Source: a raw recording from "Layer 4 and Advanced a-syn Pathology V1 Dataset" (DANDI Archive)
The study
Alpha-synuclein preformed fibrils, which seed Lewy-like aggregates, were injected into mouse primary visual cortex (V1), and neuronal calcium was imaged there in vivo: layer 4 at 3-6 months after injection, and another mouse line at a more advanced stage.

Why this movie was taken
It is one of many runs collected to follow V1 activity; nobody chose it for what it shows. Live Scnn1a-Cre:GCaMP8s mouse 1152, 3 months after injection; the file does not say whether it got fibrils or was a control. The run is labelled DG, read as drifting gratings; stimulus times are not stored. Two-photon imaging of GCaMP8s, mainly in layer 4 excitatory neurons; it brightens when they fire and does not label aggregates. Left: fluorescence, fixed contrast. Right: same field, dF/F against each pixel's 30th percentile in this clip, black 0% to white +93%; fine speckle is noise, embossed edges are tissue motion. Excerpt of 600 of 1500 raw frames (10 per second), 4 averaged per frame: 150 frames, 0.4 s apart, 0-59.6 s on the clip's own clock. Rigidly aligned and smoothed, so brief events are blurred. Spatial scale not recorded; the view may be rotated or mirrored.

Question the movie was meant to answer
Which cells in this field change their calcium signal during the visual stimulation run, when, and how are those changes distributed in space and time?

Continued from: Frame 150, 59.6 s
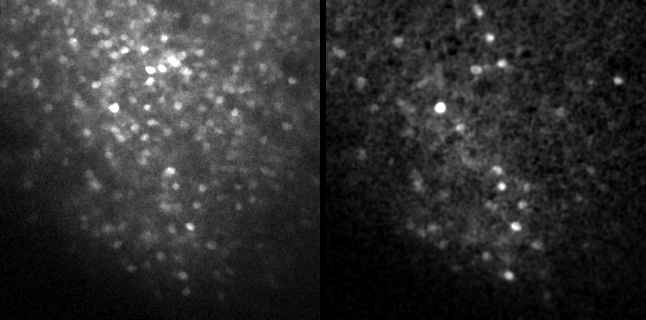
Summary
Mainly layer 4 excitatory neurons take in thalamic drive, amplify it locally and pass it on. When they spike, calcium enters and GCaMP8s brightens, then fades as calcium is cleared. Over the minute, small scattered groups took turns firing while most labelled somata stayed near baseline. About fifteen neurons were raised at 0.0 s. A new set took over at 12-13 s, including a string of neighbours on the flank at 13.6 s. Recruitment was broad around 25.6-27.2 s and again near 39 s. A lull at 32.8 s was bridged by one upper-group cell, raised from 29.6 to 36.0 s. A row of neurons took over at 33.6 s, and its flank group led again at 38.0 and 42.0 s. Firing was still spreading at 59.6 s. A diffuse signal, probably largely neuropil, rose and fell about every 4 s, and the active somata tended to rise and fall with it.

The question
The movie answers this partly. It shows which somata brighten and when: the clearest also brighten in raw fluorescence, such as the flank cells at 38.0 s, the lower-central neuron at 53.2 s and the flank soma at 59.2-59.6 s. Active cells are scattered, with occasional local groups (13.6, 34.0, 47.6 s) whose members often start or stop at different times. In time, population activity follows a cycle of about 4 s: fluorescence is lowest near 5, 9, 13, 17, 21, 25 s and so on, and strong somatic onsets are rarest then. Another grating run from this mouse and one from a second mouse share this rhythm; a grating run from a third mouse shows no clear one, and neither do spontaneous runs from this mouse and another. Grating pacing is therefore likely, but without stimulus times no cell's response can be tied to an orientation. Fibril effects cannot be judged from one animal of unknown treatment.

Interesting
1. The 4 s rhythm is probably stimulus-locked. Nearly label-free tissue gains only about 3% of the brightness that tissue gains, which argues against uniform light leak, and most silent bright somata do not dim as the haze rises, which argues against focus as its main cause. Gratings also drive strong neuropil signals in layer 2/3 of mouse V1 (PMC5519560). Confidence in the rhythm is high; in gratings as its cause, moderate to high. Test it against the stimulus log and with the screen shielded.

2. Some neurons stay raised across lulls that silence most others, notably the upper-group cell from 29.6 to 36.0 s. They could have broad tuning, high excitability or altered inhibition. Confidence in prolonged calcium is moderate to high; in its cause, low. Compare repeated trials in fibril and control mice, with aggregate labelling afterwards.

3. The set of responders tends to carry over from one cycle to the next, then changes abruptly near 12.4, 24 and 33.6 s. A change of grating, a change of behavioural state or a small shift in imaging depth could do this; a few bright somata truly dim at 27.2 s. Confidence in the switches is moderate; in their cause, low. Test with stimulus and running logs and a calcium-insensitive reference.

